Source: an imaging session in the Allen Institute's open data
# Two pictures out of eight slowly turn up the VIP cells in a patch of visual cortex

Show a neuron the same picture again and again, and its response usually fades. Most of the 19 VIP interneurons recorded here, in the primary visual cortex of one mouse, did the opposite, but markedly so for only two of the eight pictures on offer. When either picture began to repeat, the cells climbed together for about five seconds and stayed high for as long as the picture kept returning. A change of picture brought them back down.

On a faster timescale the same cells disagreed with one another. Some were cut short by each flash and surged when a flash was left out. Others were driven by each flash and answered twice as strongly when the picture changed. Other work has linked ramping between flashes to familiar pictures, and being driven by flashes to novel ones. Here, in the mouse's second session with a new set of pictures, the two behaviours ran side by side in neighbouring cells.

## The circuit and the experiment

VIP cells are inhibitory neurons named for a peptide they make, vasoactive intestinal peptide. They mainly inhibit somatostatin interneurons, which inhibit the excitatory pyramidal cells and also inhibit the VIP cells in return. Active VIP cells are therefore thought to loosen a brake on the local circuit. They are known to be recruited by locomotion, to favour weak contrast and often to be suppressed by strong contrast (Millman and colleagues, eLife, 2020). Only VIP cells were recorded here, so everything said below about their partners is inference.

The cells lay 175 micrometres deep, in layer 2/3, in a field about 350 by 400 micrometres. They carried the calcium indicator GCaMP6f. The mouse, an adult female, had been trained to lick when a flashed picture changed. On this day the spout was withdrawn and she simply watched, with no reward, pictures she had met in only one earlier session.

For an hour a picture appeared for a quarter of a second, followed by half a second of grey. Each picture typically repeated 12 times before another replaced it. There were 352 changes, and 205 flashes were omitted without warning. Five minutes of grey came before and after, and a 30-second film shown ten times closed the session. The mouse ran for 74% of the hour, typically at 21 cm/s.

Activity below means fluorescence as a percentage above each cell's slowly varying baseline, with the surrounding background, including stray screen light, removed. Differences are given in percentage points. These values compare conditions and are not firing rates.

## Most cells build up to the same two pictures

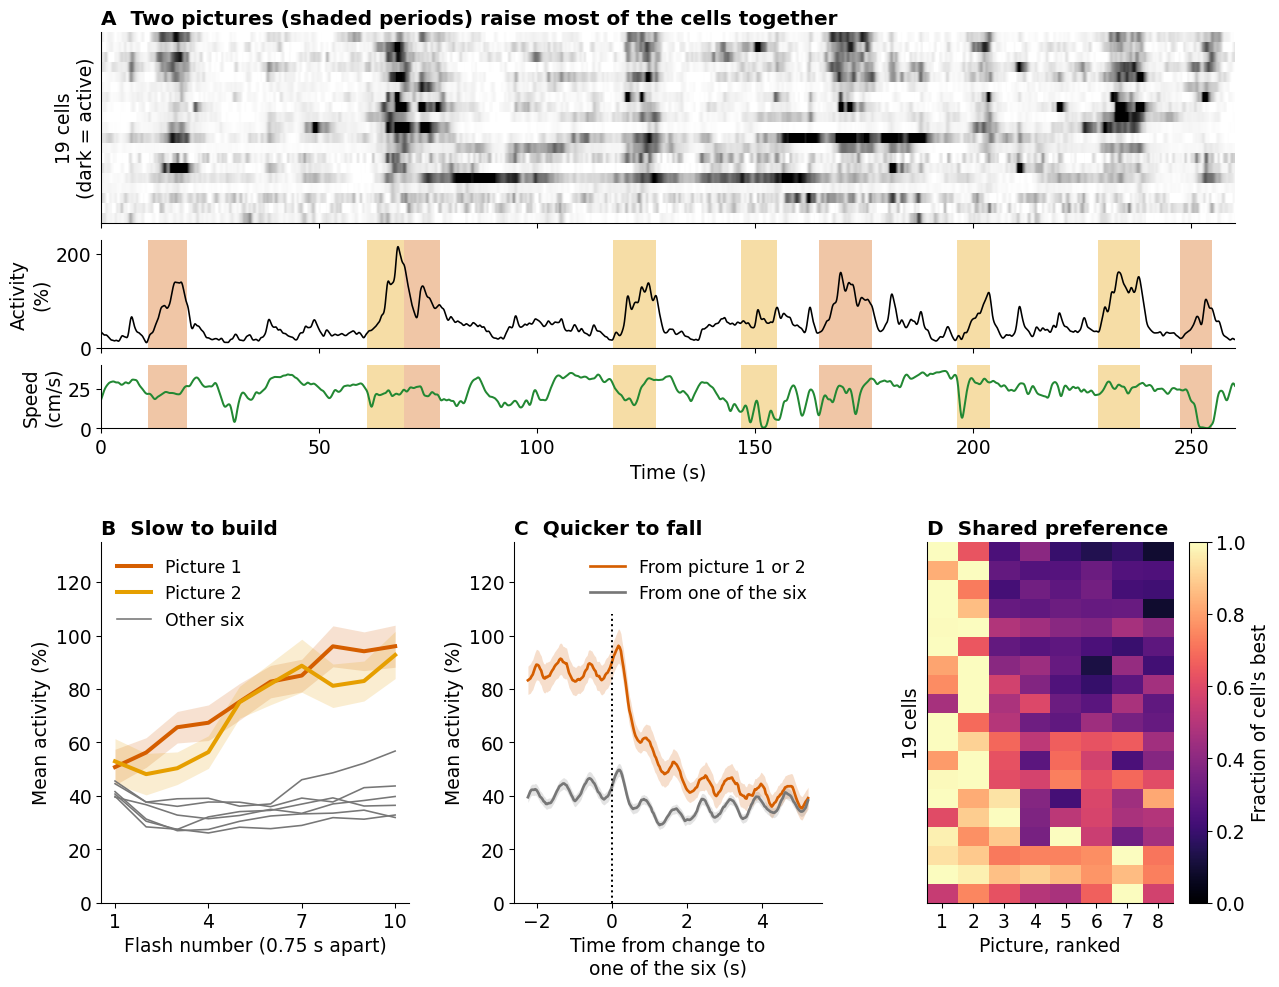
Over the sixth to tenth flashes of a picture, the cells averaged 85% activity for the two favoured pictures and 38% for the other six. The favoured pair reached 87% and 83%, while the rest ranged from 32% to 47%, the best of them climbing weakly too. None of several hundred shifted versions of the picture sequence produced even a third of that gap.

The same two pictures came first and second in every quarter of the hour, but their lead shrank from 66 points in the first half to 28 in the second. The mouse rested more by then. Even while she ran the lead was only about 40 points, because the cells had become more active during the other six.

The preference was shared (panel D). Seventeen of the 19 cells distinguished among the pictures, 15 had one of the pair as their best, and 14 were individually more active for the pair. The preferences of two different cells, measured on separate trials, typically correlated at 0.60. A cell compared with itself reached 0.86.

The preference also took time to appear (panel B). The gap was half open after about 2 seconds (95% interval 1.3 to 2.9) and levelled off near the seventh flash. Activity was still 89% from the fifteenth flash onward, when a picture lasted that long. The cells' joint activity identified the picture on 15% of held-out first flashes, close to the chance level of 12.5%, and on 39% of sixth flashes. The jump in activity at the first flash carried a little more than its level did (23%). The cells thus reported what had been on the screen for several seconds better than what had just arrived.

The mouse did not run faster or have a wider pupil during the favoured pictures. Allowing for speed, pupil, gaze, brain movement and time in the session reduced the gap only from 47 to 45 points. The surrounding tissue brightened less than a tenth as much as the cell bodies. Slow clearance of calcium may stretch the rise, but is unlikely to explain it all, since other responses here fell by half in about a third of a second.

There is a precedent. Heintz and colleagues (Nature Communications, 2022) found that VIP cells grow more active during a sustained stimulus, with time constants of about 3.5 seconds in single cells and 6 to 8 in the population, while most somatostatin cells fade. This session shows a similar growth that survives half-second interruptions and depends sharply on the picture. A plausible mechanism is that the two pictures recruit somatostatin inhibition that is weak or tires quickly, letting the VIP cells gradually win their mutual contest. Perhaps these pictures place little contrast on the part of the visual field that this patch serves. That is a guess, because the pictures were not available for inspection.

## A change of picture pushes the group down

When a favoured picture gave way to one of the other six, half of the excess activity was gone in 0.8 seconds (interval 0.6 to 1.8; panel C). That is probably quicker than the rise, although the intervals overlap. Even a change between two unfavoured pictures lowered the group. After a brief blip, activity fell by about 8 points over the next two flashes, whereas it rose by 1 point when the picture simply repeated. Eight cells showed this dip individually, and none showed a significant rise. On the 13 occasions when one favoured picture replaced the other, activity also fell, from 87% to 63% by the second flash.

The mouse reacted to changes although nothing was at stake, slowing by about 3 cm/s. Her slowing does not explain the dip, which measured 11 points on the 46 changes when she kept up her pace. The dip was not detectable when she was already still.

The dip and the build-up may be two sides of one process. A different picture would engage fresh, unadapted pyramidal cells, which would drive fresh somatostatin inhibition onto the VIP cells. Repetition would then wear that inhibition down, a little for most pictures and a great deal for two.

## Early cells fill the gaps between pictures

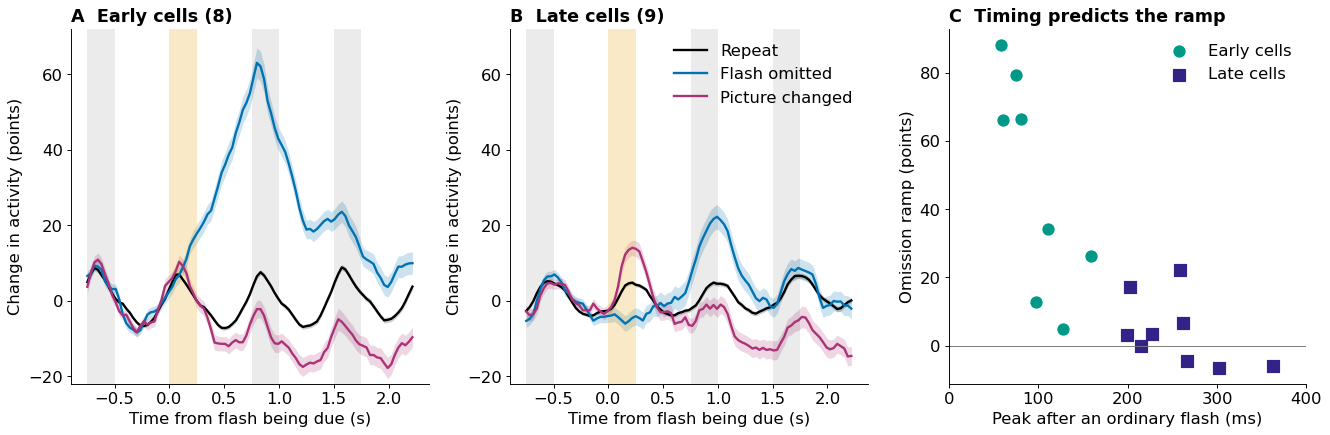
Seventeen cells followed the rhythm of the flashes, but at different moments. Eight early cells began rising during the grey interval, peaked 60 to 160 milliseconds after the picture appeared, and then fell. Nine late cells rose after the picture appeared and peaked at 200 to 360 milliseconds. The two names divide what may be a continuum. In the figure, grey bands mark flashes, and the yellow band marks the flash that was repeated, changed or omitted.

When a flash was omitted, the early cells kept climbing until the next picture stopped them. By the end of the gap they stood 47 points higher than after an ordinary flash, against 4 points for the late cells. Ten of the 19 cells had a significant ramp, including seven of the eight early cells. A cell's timing on ordinary flashes predicted its ramp closely: the earlier the peak, the larger the ramp (rank correlation −0.85, panel C).

The ramp therefore looks like the ordinary rise between flashes, left uninterrupted. It needs no knowledge that a picture was due, only recovery from the suppression that the last picture caused. Nitzan and Buzsáki (Science Advances, 2025) reached a similar conclusion from electrode recordings in visual cortex. The fixed rhythm used here cannot rule out a timed expectation.

The ramp was largely separate from the slow build-up. In the ten ramping cells it measured 45 points during favoured pictures and 43 during the others, adding to whatever level had been reached. A cell's timing said almost nothing about how much it built up (correlation 0.11).

## Late cells mark the arrival of something different

The late cells rose by 8 points to a repeated picture and by 16 points to a changed one, a factor of 2.1 (interval 1.7 to 2.6). The extra response lasted for one flash only. Early cells showed little of it. Across all cells, those with larger omission ramps had smaller change responses (correlation −0.55).

The late cells were not strictly change detectors. They rose by 18 points when the same picture returned after an omission. A longer pause was thus as effective as a different picture, which is what an excitatory input would produce if it weakened with use and recovered with rest.

Garrett and colleagues (eLife, 2020) found that VIP cells are driven by novel pictures, but are suppressed by familiar ones and ramp between them. This field held both patterns at once, in almost equal numbers, with no detectable spatial separation. The cells may be passing from the novel pattern to the familiar one at different rates. Alternatively they may belong to fixed subtypes, since molecular subtypes of interneuron are known to behave differently in the living cortex (Bugeon and colleagues, Nature, 2022).

One observation hints at learning. During running, the ramp grew from 29 points in the first quarter-hour to 64 in the last. However, it shrank in raw brightness in some cells, and several cells dimmed or brightened severalfold over the session, probably in part because the focus drifted. The growth is not secure evidence.

## Running acts as a switch, and rest weakens every visual signal

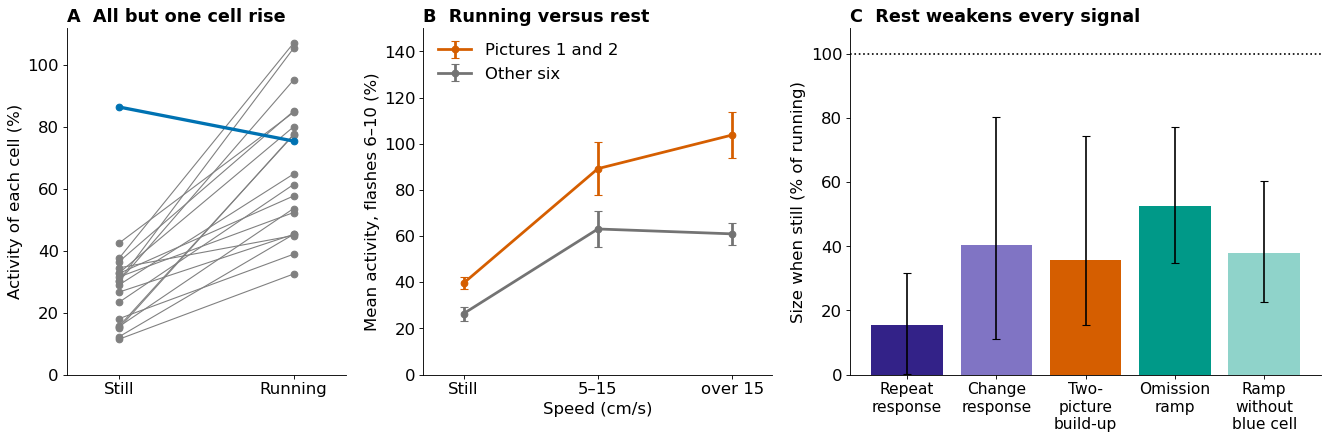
In the second half of the hour the mouse both ran and rested, so the two states could be compared over the same period, although two-thirds of her rest fell in one ten-minute stretch. Running raised mean activity from 30% to 66%, and raised it significantly in 18 of the 19 cells. The exception, blue in panel A, was at least as active at rest as during running. It also had the second-largest omission ramp.

Once the mouse was moving, more speed added little or nothing (panel B). Among all running periods, activity correlated with speed at −0.10 and with pupil size at 0.01. At rest, activity did follow the pupil (about 0.3). The pupil was 23% wider during running, so locomotion and arousal cannot be separated here. One reading is that an arousal input, such as acetylcholine, is already near its full effect at a slow walk.

Rest weakened all the visual signals (panel C). The late cells kept only 15% of their response to a repeated flash (interval 0 to 32%) and 40% of their response to a change (11 to 80%). The two-picture build-up kept 36% (15 to 74%). The early cells kept 53% of their omission ramp (35 to 77%), but owed part of that to the exceptional cell, which ramped fully at rest. The other seven kept 38% (23 to 60%). In a resting mouse, then, routine flashes nearly vanished from these cells, while changes, omissions and favoured pictures registered at a little over a third of their running strength. Losing a steady arousal input could do this, by leaving the cells further from threshold for every kind of signal.

Whether pictures or behaviour mattered more depended on what the mouse was doing. In the first half-hour, when she ran almost without pause, the picture sequence predicted 56% of the held-out variation in group activity, and running with pupil size predicted none. In the second, when she also rested, the order reversed: about 5% for the pictures and 18% for running and pupil.

## Grey releases the early cells, and the film's start excites the late ones

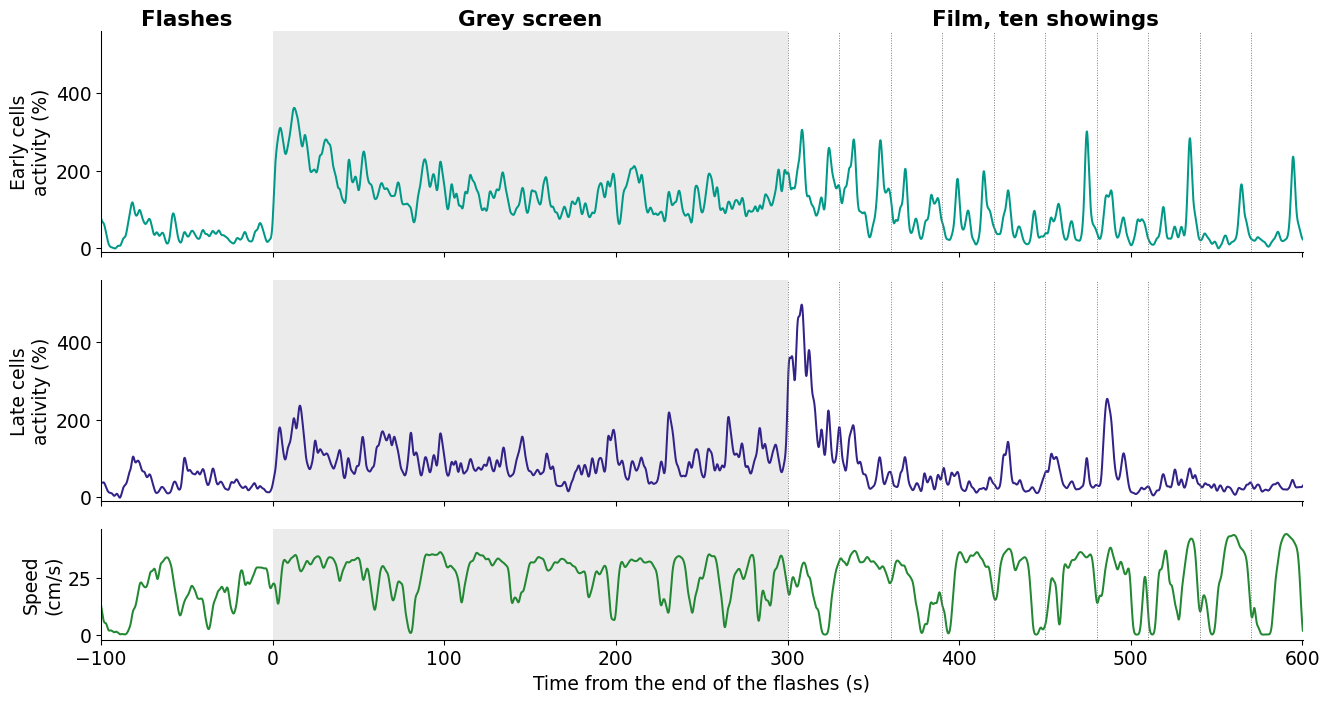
The end of the flashes was in effect an omission lasting five minutes. The early cells leapt from 35% to 245% within two seconds, with two of them supplying over half of that. The late cells had by then moved only from 40% to 59%, and followed about a second later. Both groups then stayed raised, at 124% and 103% in the final minute of grey. At similar running speeds, the group was twice as active on grey as it had been during the six unfavoured pictures late in the hour. The net effect of most pictures on these cells was therefore suppression.

The cells that gained most from this final grey also built up most to the favoured pictures (correlation 0.60, though only 0.21 for the opening grey). This fits the idea that the build-up is an escape from suppression. One result goes against the simplest version of that idea. The grey period at the start of the session produced only 59% activity during running, well below the 100% that the favoured pictures produced soon afterwards. Those pictures may add some excitation, or an hour of stimulation may leave a rebound that inflates the later response to grey.

The start of the film produced the largest burst of the whole session. Mean activity was 219% during the first showing, 108% during the second and 51% over the remaining eight. All 19 cells were more active in the first showing than in those eight, but the late cells led, with 265% against 167% for the early cells. The mouse was not running faster and her pupil was no wider. The division seen in single flashes thus reappeared over tens of seconds, with early cells favouring the removal of stimulation and late cells its arrival. Not every beginning had this effect on the group: the first half-minute of flashes had lowered it from 68% to 39%. Each of these transitions happened only once, so their sizes are single observations.

## The cells fluctuate as one loose group

After the pictures, running, pupil, gaze and brain movement were accounted for, the cells still rose and fell together. All 171 pairs were positively correlated, with a mean of 0.20, where time-shifted records gave less than 0.01. One common fluctuation carried 25% of the remaining variation, against about 7% by chance. Leaving out the periods around large eye movements lowered the mean correlation only to 0.16.

Particular partnerships were stable. The pattern of strong and weak pairs matched between the two halves of the hour (0.76) and partly persisted on the final grey screen (0.42). Distance made no detectable difference between 20 and 350 micrometres. Early and late cells did not form opposing teams: mixed pairs correlated at 0.19, between pairs of early cells (0.17) and pairs of late cells (0.26). A widely distributed common input could produce this, including one tied to movements that were not measured. So could mutual excitation, since some VIP cells release acetylcholine onto one another (Granger and colleagues, eLife, 2020).

No cell was indifferent to everything shown. Two neither followed the flashes nor distinguished the pictures, but one of them ramped during omissions, and the other was among the 18 cells that followed the film repeatably. Silent VIP cells could easily have been missed, because cells are found by their fluorescence.

## What this suggests about the circuit

In this patch of cortex, three influences combined in the VIP cells. Behavioural state set how strongly they could respond. Each flash interrupted some cells and excited others within a few hundred milliseconds. Over seconds, the identity of the repeated picture set a level that most of them shared.

If VIP activity releases pyramidal cells from inhibition, as other work indicates, then that release is not uniform across a running mouse's visual experience. Here it would be greatest on the blank screen after the flashes, at the start of the film, and after several seconds of two particular pictures. This is one field in one mouse. The contrast explanation makes a testable prediction: a patch serving a different part of the visual field should build up to different pictures.

